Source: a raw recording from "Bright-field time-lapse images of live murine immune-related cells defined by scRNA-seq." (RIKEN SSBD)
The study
The depositors filmed single live mouse cells, isolated each with an automated cell picker and profiled it by single-cell RNA sequencing, which gave its type. One set covers three cell lines (T cell, leukemia, hematopoietic progenitor); the other covers CD4+ T, CD8+ T and B cells among primary peripheral blood mononuclear cells (PBMCs).

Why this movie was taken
It is one of many recordings linking a live cell's bright-field images to its sequenced type, and was not chosen for a particular event. It shows one primary CD4+ T cell, typed after filming. Nikon Ti2-E inverted microscope, 20x objective, one focal plane, one greyscale panel. There is no fluorescent marker: brightness is optical contrast and depends on focus. 30 frames, 1 min apart, 0 to 29 min. The field is a 32 x 32 µm crop, enlarged 4x (bicubic) from 100 x 100 px (0.08 µm per pixel as shown), so the enlargement adds no detail. Contrast is fixed; no frames were dropped or averaged. The crop appears to be re-centred on the cell (inferred), so travel across the dish cannot be read. No treatment, stimulus or control is recorded; medium, temperature and substrate are unknown.

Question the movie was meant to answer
What do the shape, size and bright-field texture of this cell look like over 29 min, and do they change?

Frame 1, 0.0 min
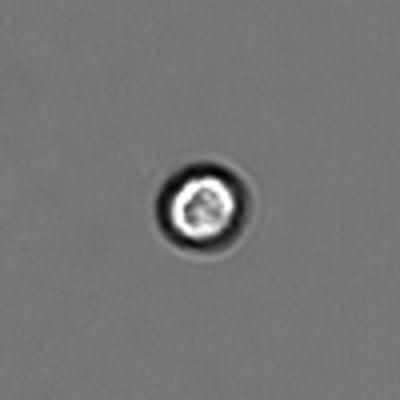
The T cell is round and unpolarised at the start, as expected of a circulating CD4+ lymphocyte that is neither crawling nor spread on a surface. Its dark outer rim is about 7 to 8 µm across, in the range known for small, resting mouse T cells; diffraction blurs the true membrane position. Such cells are mostly nucleus, with condensed chromatin and a thin shell of cytoplasm holding a few mitochondria. Under the membrane, a contractile actin cortex keeps the cell rounded and supports short microvilli, too fine to resolve here. In other work, chemokine or antigen-receptor signals make this cortex reorganise within minutes into a leading edge and a trailing uropod, or a flattened contact.

No stimulus is recorded, so the movie asks how steady the cell's shape, size and texture are over 29 min. For now it shows no lamellipodium, uropod or large bleb. The rim is softer on one flank, which could be a slight membrane bulge or a tilt of the cell in the focal plane. The mottled centre probably reflects nucleus and overlying organelles, but without a label, refraction by a near-spherical cell could produce much of it. The compact, smooth outline suggests an intact cell, though one frame cannot prove viability.

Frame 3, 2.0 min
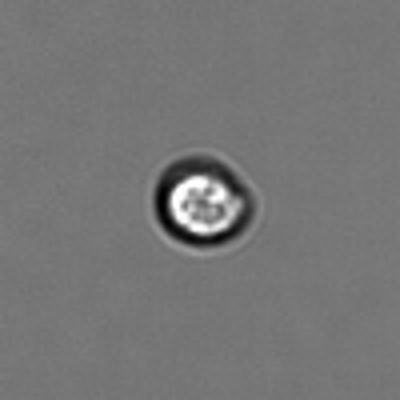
The T cell loses its round symmetry and pushes out a short, blunt bulge on one flank. It is still nearly circular at 1 min, so most of this change falls within the following minute. By 2 min the flank is drawn into a low point, with one adjoining side flattened, and the cell is only about half a micrometre longer along that axis. The bulge lies on roughly the side where the rim was already softer, which favours a real membrane bulge there over simple tilt.

Two mechanisms fit: the cortex may have weakened locally so that myosin-driven pressure inflated a bleb, or branched actin may be pushing out a small pseudopod. Blebs in other cells grow within seconds and retract in about a minute, so later frames should help. Rolling of an already uneven cell could also contribute.

The central mottling breaks into several dark spots, probably through organelle movement or rotation, though focus may add to it. Nothing yet indicates stable polarity or crawling.

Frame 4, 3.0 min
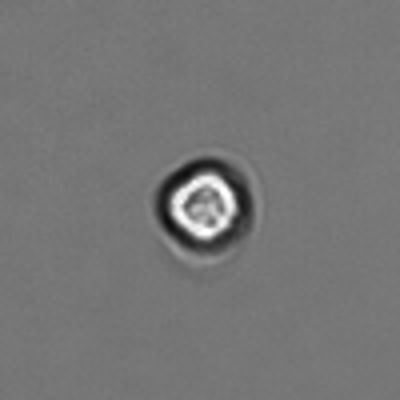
The T cell loses the pointed bulge within a minute and starts a new protrusion about a quarter-turn away, while the rest of the body becomes a blunt, rounded diamond with several flattened sides. The new protrusion is a faint dome: a pale crescent lies against the dark rim, and a weak grey edge beyond it ends about 2 µm outside the body. Thin cytoplasm with few organelles would give such low contrast, so it is probably a bleb just forming or a thin pseudopod. A focus change alone should have altered the fringe all around the cell, but the extra edge is on this side only.

The body measures about 8.1 by 7.5 µm, so it changes shape without obvious swelling. Quick loss of the first bulge fits a bleb pulled back as actin and myosin reassemble beneath it, but a short-lived pseudopod would look the same at one frame per minute, and rolling could have carried it out of profile.

The former bulge flank keeps a softer, less even rim. Flat sides meeting at blunt corners suggest that cortical tension varies around the cell, probably through local actomyosin remodelling. The central dark spots have merged into a more continuous grey patch, as organelles shift or the cell turns. No lasting front or rear has formed.

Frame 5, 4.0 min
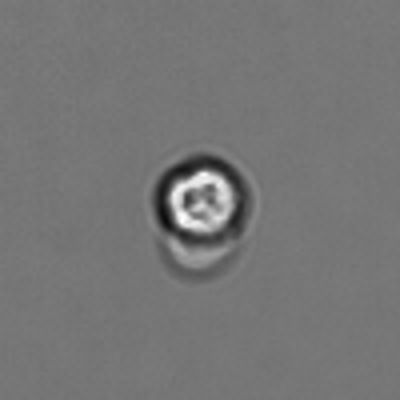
The T cell enlarges the faint dome that began a minute earlier into a smooth, pale protrusion reaching about 2.5 µm beyond the body on a base nearly as wide as the cell. This may be a bleb: membrane has come away from the actin cortex, or the cortex has given way, and internal pressure drives fluid cytosol into the gap. Its weak contrast and lack of granules suggest dilute cytoplasm without organelles, while the dense body keeps its dark rim along the base and stays about 7.8 µm wide.

Its speed and size leave room for doubt. In primary cytotoxic T cells made to bleb by Arp3 loss, blebs averaged about 3 µm across, expanded in about 19 s and retracted in about 32 s, and control cells made none (PMC7028084). This dome is broader and has lasted about a minute already, so a thin actin-driven lamella or pseudopod remains possible, although the even, rounded edge favours a bleb.

Prompt retraction would point to cortex repair. Persistence or further swelling would raise concern about injury or early death. The body now has a shallow dent on the opposite side, and its mottling has rearranged, probably as contents shift or the cell turns.

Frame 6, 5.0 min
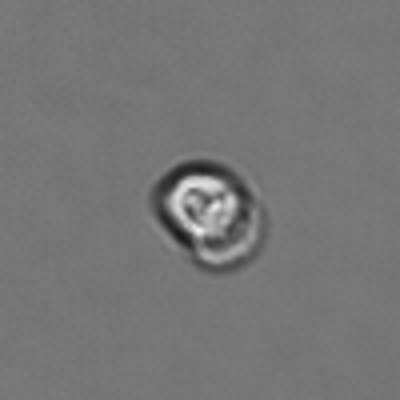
The T cell keeps a protrusion on the same general side, but its centre shifts about 45° around the body and its interior changes. The former smooth, pale dome is now a shallower cap, about 2 µm beyond the body, with a bright inner margin. Its base no longer has an even dark rim: patchy, denser material lies between body and cap, probably cytoplasm and perhaps organelles flowing in across a disrupted cortex.

The shift could reflect the old bleb being pulled back on one flank while membrane detaches on the neighbouring one, as in blebs that travel around the perimeter of other cells. Whole-cell rotation could also contribute, since the central mottling has rearranged too. A sharp notch marks one edge of the cap, and the body flank beside it has straightened, suggesting local cortical tension there.

The protrusion persists without ballooning, so runaway swelling is not evident. An actin-driven front is now more plausible than at 4 min, but one axis held briefly is not established polarity.

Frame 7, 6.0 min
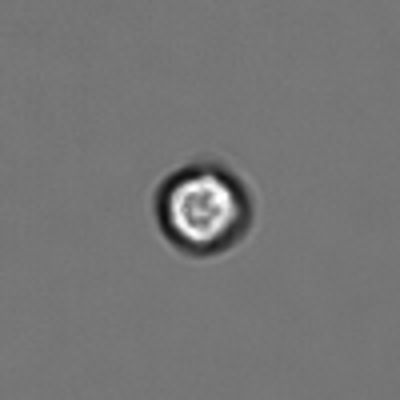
The T cell takes back the whole cap within a minute and rounds up to about 7.8 µm across, close to its starting size. Either of two processes would do this: in a bleb, actin reassembles under the detached membrane and myosin II then pulls it in; in a pseudopod, the actin network collapses. The last step is fast enough for a bleb, but protrusion on this side persisted in one form or another from 3 to 5 min, longer than the sub-minute blebs measured in Arp3-depleted T cells (PMC7028084). Migrating T cells also extend and retract their fronts on a cycle of about 100 s (PMC9090490), so the timing cannot decide, and rolling could hide a remnant above or below the body. The dark rim is closed again but broader and softer on the flank that carried the cap, where excess membrane probably still lies in folds or a low bulge.

The protrusion did not mature into a leading edge, and its reversal argues against progressive injury. The centre is again a compact mottled patch inside a stronger bright band, consistent with contents drawn back into a rounder, thicker body, though a focus shift could contribute. A faint swelling outside the rim, roughly opposite the side where the dome first formed, may be a new bleb starting.

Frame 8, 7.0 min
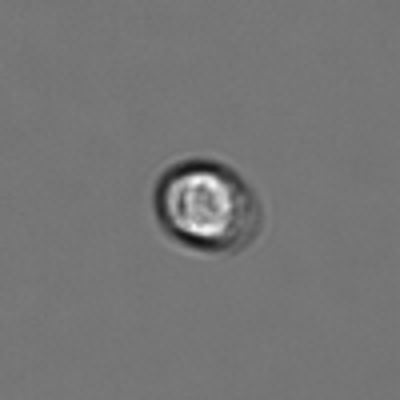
The T cell bulges out again on the flank that still had the broad, soft rim at 6 min, lengthening from about 8 to 9.1 µm while staying about 7.3 µm across the other way. The cortex there had probably not fully re-formed or reattached, so pressure could lift the membrane again. The low, pale, round-edged cap fits a bleb. Its base holds patchy material and thin curved lines, which could be old cortex left behind, new actin assembling or cytoplasm flowing in, although diffraction also produces arcs.

The faint swelling on the far side, which the 6 min note suggested might be a new bleb, did not grow; the rim beside it is now smooth and dark.

Repeated protrusion from one flank hints at a lasting asymmetry, either a weak patch of cortex or early polarity. A pseudopod remains possible. One adjoining side has flattened, and a dark slit appears inside the body away from the cap, probably from shifted organelles, a membrane fold or rotation.

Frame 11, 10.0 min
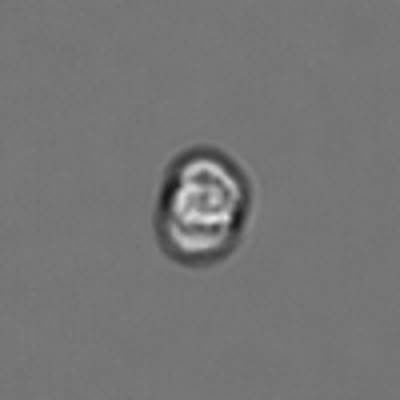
The T cell takes back most of its second cap within a minute, staying slightly drawn out along the cap's axis (about 8.3 by 7.5 µm) through 9 min, then abruptly lengthens to about 9.9 µm while remaining about 7.4 µm across. Streaks at 9 min suggest that the former cap flank still carried folded membrane or uneven cortex.

The new long axis lies roughly across that flank, so the early polarity suggested at 7 min looks less likely. One end points toward the side that carried the first dome at 4 min. The outline is a straight-sided oval with no measurable waist. Inside it, bright bands and dark arcs suggest two rounded masses that overlap, and the rim is darkest on two oblique flanks where they would meet. Both ends have a paler rim but are bright inside, unlike the earlier weak caps, so they probably hold thicker cytoplasm.

The cell may be pushing out at both ends, or an elongated body seen partly end-on may be tipping into the focal plane. A band of actomyosin could be tightening around the middle, as crawling lymphocytes can do, but no narrowing shows yet. The larger outline could therefore reflect flattening or turning rather than swelling. Division is unlikely, as no mitotic stages were seen before this sudden change.

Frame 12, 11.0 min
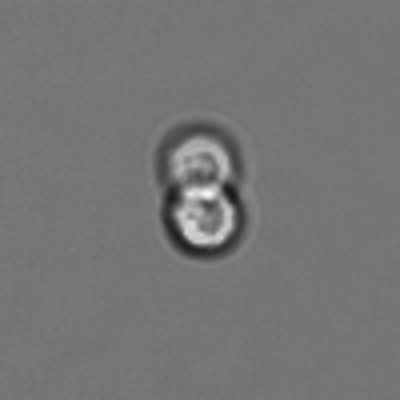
The T cell becomes two-lobed within a minute, about 11.3 µm long with nearly equal lobes about 7 µm wide joined at a shallow waist. The outline narrows only to about 6.4 µm between them, although dark wedges reach further in and blur may hide a deeper groove. A contractile band of actomyosin could be squeezing the middle and pushing contents both ways. Both lobes hold mottled material, so two empty blebs now look less likely, and the nucleus may span the neck, but it cannot be identified here.

One lobe has a paler, softer rim, probably because it lies at another height; the other keeps a crisp, dark edge. The long axis has also turned by nearly 20° since 10 min. Both points suggest an elongated cell that is tilting or turning, so part of the lengthening may be a change of view. The projected area is now about 1.4 times its value at 9 min. If both lobes were as thick as they are wide, the volume would be well above that of the starting sphere, so the cell must be flattened, have been tall before, or overlap a second cell.

The first two are plausible: another CD4+ T cell in this set lengthens from a round profile to about 14 µm within a minute, with a similar rise in area, and rounds up again. The symmetry resembles cytokinesis, but the small size and sudden onset argue against it. Re-rounding would favour a reversible change; lasting separation would favour division.

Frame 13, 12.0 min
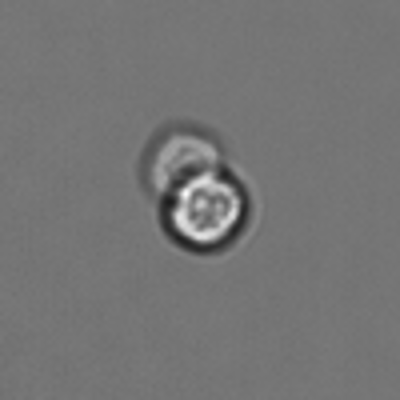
The T cell keeps its full length, about 11.3 µm, but its two lobes become unequal. One rounds into a dense body about 7.5 µm across; the other stays about as wide yet fades to a pale, blunt lobe reaching about 3.7 µm beyond it. The outline area hardly changes, so the pale lobe has not shrunk much. More likely it has thinned, lost dense contents or moved to another height, partly under or over the body, whose dark rim now nearly closes across its base. If this is one cell, compact mottling in the body may mark the nucleus, leaving thinner cytoplasm in the lobe; faint arcs inside could be actin or folded membrane. This asymmetry weakens the case for division.

The lobe's less rounded edge and internal texture suit a flattened pseudopod better than a fluid-filled bleb. Its axis has swung about another 20° in the same sense as in the previous minute, which fits a cell that is turning and tilting, though sideways growth could contribute.

The body is near full size with the lobe added. Flattening or tilt could explain this, and so could a second cell partly hidden at another height.

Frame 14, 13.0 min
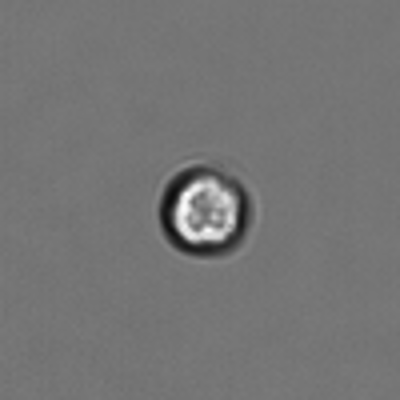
The T cell loses the entire pale lobe from view within a minute and is nearly round again, about 7.5 µm across, with a dark rim closed over the former base. Its outline area falls from about 69 to 45 µm². This meets the 11 min test: return to one compact body favours a reversible shape change over division. Cortical tension may have drawn the lobe's contents inward as the waist relaxed, or the elongated cell may have tipped upright, so that it is now seen end-on.

The rim stays dented where one edge of the lobe's base met the body, with a faint smudge just outside, so excess membrane may still be folded there. The bright inner band is scalloped and the central mottling has rearranged, which fits contents resettling or the cell turning.

The body hardly widened while taking in the lobe, so the lobe was probably thin, or the cell became taller; the stronger rim contrast fits a thicker or upright cell, though focus could add to it. No separate cell appears nearby, which weakens the two-cell idea, but one lying directly above or below remains possible.

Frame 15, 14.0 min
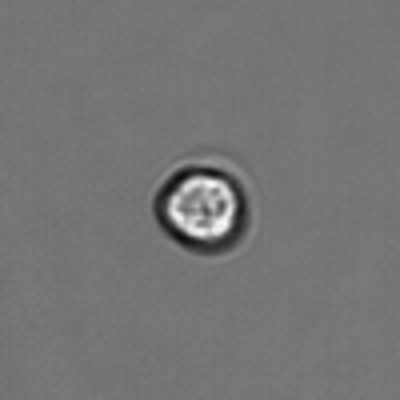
The T cell stays compact but lifts a faint, shallow dome where the pale lobe had been, and shifts its other deformations around the perimeter. Outside the dark rim lies a broad pale crescent, with a weak grey edge beyond it about 1.5 µm from the body. This is the same low-contrast pattern that began the large dome at 3 min, and it is absent from the other sides, so it is probably a new bleb or thin pseudopod; a height change would have widened the fringe more evenly.

The dent left at 13 min smooths out beneath it, so the membrane there has probably been drawn taut or its fold taken up by the new bulge. Meanwhile the cell pushes or is squeezed into a blunt corner on another flank, between two straightened sides. It measures about 7.9 by 7.1 µm, a redistribution of shape without clear swelling, probably driven by uneven cortical tension; turning of an already angular cell could look similar.

The central mottling has rearranged into new dark spots, consistent with shifting organelles or rotation. The single closed outline further supports a reversible shape change over division.

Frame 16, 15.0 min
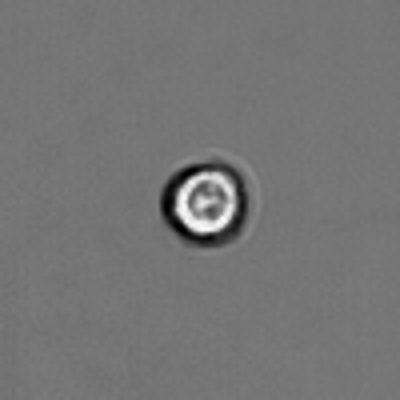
The T cell tightens into its most compact, rounded form so far. It withdraws the shallow dome seen at 14 min: the grey outer edge is gone, leaving only a thin, faint arc about 1 µm outside the dark rim and a small smudge, which could be a membrane fold or simply a diffraction fringe. So brief a dome, gone within a minute, fits a bleb pulled back by re-formed cortex, although a thin pseudopod could collapse as fast.

The blunt corner is drawn in too, and the body shrinks to about 7.0 by 6.9 µm. Cortical tension has probably evened out around the perimeter, pulling the sides inward and making the cell taller. That fits the thicker, smoother bright band and the contents gathered into a round patch about 3 µm wide, although a small focus change could produce the same pattern. Real volume loss cannot be judged from one plane. The rim beside the former dome is thinner and slightly pitted, so the cortex there may still be uneven.

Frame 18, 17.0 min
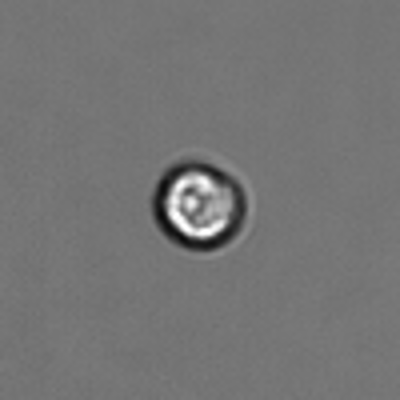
The T cell relaxes from its compact form and becomes uneven inside. It widens to about 7.9 µm along one axis and 7.2 µm across, while the bright inner band opens on one side, first with streaks and mottled material at 16 min, then with a smooth, pale sector by 17 min. The dark mottling now sits toward the opposite side. Fluid cytosol has probably gathered in the pale sector, leaving the nucleus and organelles behind.

The sector lies obliquely to the long axis, and the outline beside it hardly moves outward, so this is not a clear outward bulge. A low bulge overlapping the body, seen from above or below, would fit, with the shallow notch at the sector's edge as its neck; so would contents shifting inside an intact cortex, or the cell turning. The arc outside the rim stays about as bright as at 15 min and lies only slightly closer, so it is probably a fringe. The outline stays closed and nearly round, without a lasting front or rear.

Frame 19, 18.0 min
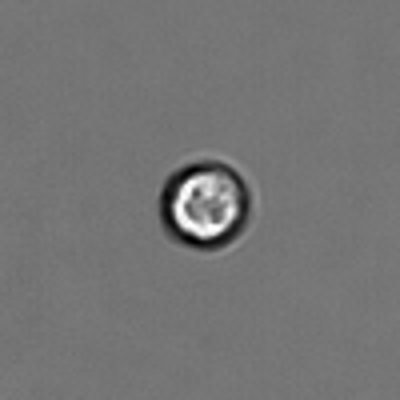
The T cell becomes nearly circular again within a minute, about 7.4 µm across, by shortening along its former long axis and widening slightly across it. The notch is smoothed out, the pale sector has largely gone, and bright band now covers much of that side. Cortical tension may have evened out, or a low bulge overlapping the body may have been pulled back as actin re-formed under it; a turn of the cell could also carry the sector out of view.

Beside the former notch the inner band is still broken by grey, spotted material and the rim is thin. Another, quiet CD4+ T cell from the same plate shows a paler rim and band on the same side of the field through most of its recording, so uneven lighting probably supplies part of this, and it cannot be read as weak cortex alone. The dark mottling, displaced at 17 min, now spreads across the centre as several patches, as expected if organelles move back when the cytosol returns. Rotation or focus could contribute. No front or rear has formed.

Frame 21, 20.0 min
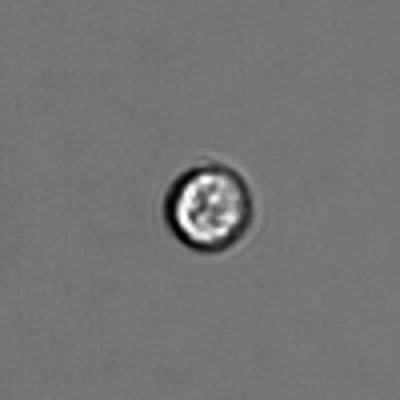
The T cell makes and takes back another small deformation while its interior stays lopsided. By 19 min it has drawn out a blunt corner beside a flattened side, about 8.0 µm long and 7.2 µm across. By 20 min the corner is gone and the cell is round again, a little over 7 µm in both directions. Uneven cortical tension, or a small bleb that was quickly repaired, would fit; slight turning of an uneven cell could also contribute.

The side that looked incompletely recovered at 18 min still has a thinner rim and a grey, broken inner band, with the dark mottling set toward the opposite side. The displaced mottling suggests a real shift of contents, but the pale rim and band lie on the side that is also weaker in a quiet cell from the same plate, so part of the unevenness is probably lighting. A faint, short arc lies just under 1 µm outside the rim nearby; it may be a membrane fold or tiny bleb, although a diffraction fringe is possible. Nothing here amounts to a leading edge.

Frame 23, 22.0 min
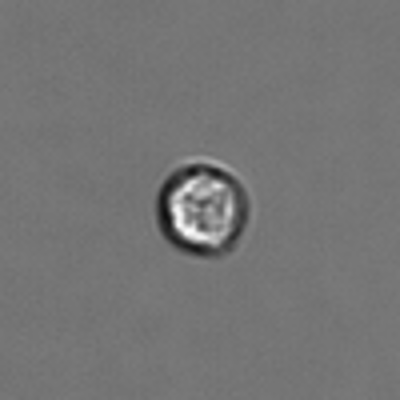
The T cell evens out its rim and then relaxes into a slightly broader, angular shape. At 21 min it is round, about 7.5 µm across, with contents gathered inside a thick bright band. By 22 min it has drawn out a blunt corner, measuring about 8.0 µm along that axis and 7.4 µm across. The band is thinner and angular, and the mottling spreads widely. This resembles the tighten-then-relax sequence from 15 to 17 min, suggesting that cortical tension rises and falls, letting contents spread as the cell flattens. The rim fades around the whole cell, so a small height change could also produce much of this.

The rim is again palest on the side that was uneven at 20 min, where lighting favours a weak rim, so a local loss of cortex cannot be concluded. The short arc seen at 20 min is gone, which suits a small fold or bleb being absorbed. A brighter crescent now lies outside the rim, but without the grey outer edge that marked the domes at 3 and 14 min, so it is probably a fringe.

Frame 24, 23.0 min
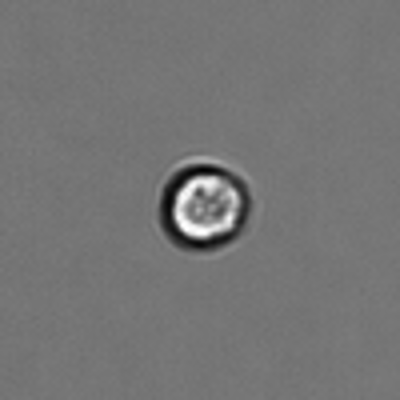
The T cell tightens again, taking back the blunt corner within a minute and shortening along that axis from about 8.0 to 7.4 µm. This is another turn of the tighten-then-relax pattern, probably driven by renewed actomyosin tension that pulls the corner in and makes the cell rounder and taller. The darker rim, thick smooth inner band and contents gathered into a compact patch fit that, although a small height or focus change would strengthen rim and band in the same way.

Where the corner was, the side is now flattened and the inner band slightly notched, so membrane there may still be folded or the cortex unevenly taut. The rim darkens on every side, including the pale one, where it remains thinnest, as the lighting would lead us to expect. The crescent outside the cell persists without swelling into a dome, which favours a fringe over a new bleb. One distinct dark spot beside the mottling could be an organelle or a fold.

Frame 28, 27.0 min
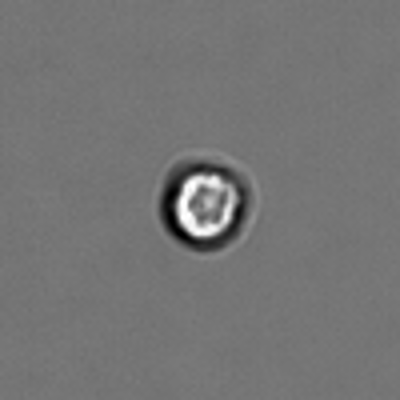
The T cell keeps remodelling without settling into polarity: it stretches briefly, rounds up and then softens on a different flank. At 24 min it is an oval about 8.2 by 7 µm, with mottling drawn out along the same axis, suggesting that cortical tension squeezed the sides and carried contents with it. No waist forms, unlike at 11 min, and the cell is round again by 25 min, a little over 7 µm across. An uneven cell turning could look similar.

At 25 min the inner band opens again on the side where lighting weakens it, but by 26 min it has closed there and a low grey shoulder lies outside the rim on roughly the opposite side. That is against the lighting, so it is probably a real shallow bleb or loose membrane. By 27 min the soft rim spreads over a neighbouring flank, while contents gather inside a thick, scalloped band, as in earlier tightening, though focus may add contrast. Any weak patch of cortex therefore shifts around the cell, or the cell rotates.

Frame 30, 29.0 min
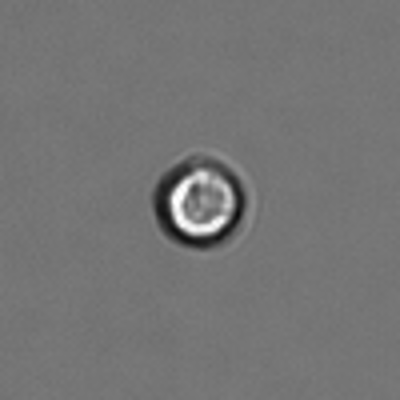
The T cell firms up its soft flank and then yields beside it, ending the movie still remodelling. By 28 min the loose rim seen at 27 min has tightened into a more even, dark outline, probably as cortex re-formed beneath the membrane. By 29 min the cell forms a low, blunt corner next to that region, between two straightened sides, with a much paler rim over it and a small break in the inner band. A shallow bleb or locally slack cortex would fit, though slight turning could also show an uneven side. The cell stays about 7.5 µm across, so this is reshaping without clear swelling.

Over 29 min the cell made caps and one two-lobed form with a shallow waist, mostly in the first 13 min, then smaller deformations, each reversed within minutes. It ends near its starting size, with no lasting front or uropod. Such repeated recovery is what an active, self-repairing actomyosin cortex would produce, though part may be the cell turning and tilting, and it argues against progressive injury. Whether a stimulus or handling caused the activity is unknown.

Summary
This CD4+ T cell behaves as a pressurised body whose cortex probably yields locally and then repairs. It began round, about 7 to 8 µm across, and formed a blunt bulge at 2 min. A faint dome appeared at 3 min, reached about 2.5 µm beyond the body at 4 min, shifted round the cell at 5 min and was withdrawn by 6 min. It could be a bleb or a thin pseudopod. A second cap formed at 7 min and was mostly retracted within a minute. At 10 min the cell lengthened to an oval, and at 11 min it was two-lobed, about 11.3 µm long, with a shallow waist. At 12 min it was just as long, but one lobe had paled and partly overlapped the body; its axis turned about 20° a minute over these frames. By 13 min it was one compact body again, which favours a reversible change over division. Smaller changes followed: a faint dome at 14 min, tightening at 15 min, a pale internal sector at 17 min, a brief oval at 24 min and a blunt corner at 29 min. No deformation became a lasting front or uropod. Without labels, the roles of actin and myosin are inferred, and turning, tilting or focus changes could contribute.

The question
The movie clearly shows that the cell's profile and texture change, but only partly explains why. Its resting form is a near-round body, mostly 7 to 8 µm across, with a dark rim, a bright inner band and a mottled centre (0, 6, 13, 18 and 29 min). Protrusions at 4, 5 and 7 min and the two-lobed forms at 11 and 12 min depart strongly from that form; each is reversed within minutes. The outline area rises to about 1.5 times its resting value at 11 to 12 min and returns to it by 13 min. The final size, about 7.5 µm, shows no clear net growth, though volume cannot be measured in one plane. Mottling rearranges repeatedly, through organelle movement, rotation or focus, which cannot be separated here. Three other CD4+ T cells from the set span the same range: one stays near-round, with only small, brief distortions, while two lengthen to about 12 to 14 µm and round up again.

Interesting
1. Large deformations stop after 13 min, apart from a faint dome at 14 min. The cell may be settling after handling, or this may be chance: another CD4+ T cell had isolated bursts near 8 and 23 min, which favours chance. The decline is clear here; its cause is uncertain. Film many cells for longer, vary the rest period and light dose, and test myosin II inhibition.

2. The two lobes at 11 min look too large for one sphere simply remodelled. Another CD4+ T cell raised its outline area by about 40% in a minute and recovered, so an upright cell tipping over, or flattening, is more likely than a hidden second cell. Confidence is moderate. Z-stacks with membrane and DNA dyes would measure height and volume and count nuclei; the sequencing profile could be checked for a doublet.

3. One side kept a thin rim or broken inner band in many frames from 13 to 25 min. A quiet cell from the same plate is weaker on the same side of the field, so much of this is probably lighting, and a locally weak cortex is not established. The domes at 3 and 14 min and the soft rim on the opposite side at 26 min are better evidence of local yielding. Rotate the dish to separate optics from cell, and image F-actin and phosphorylated ezrin with a surface mark, at intervals of a few seconds.

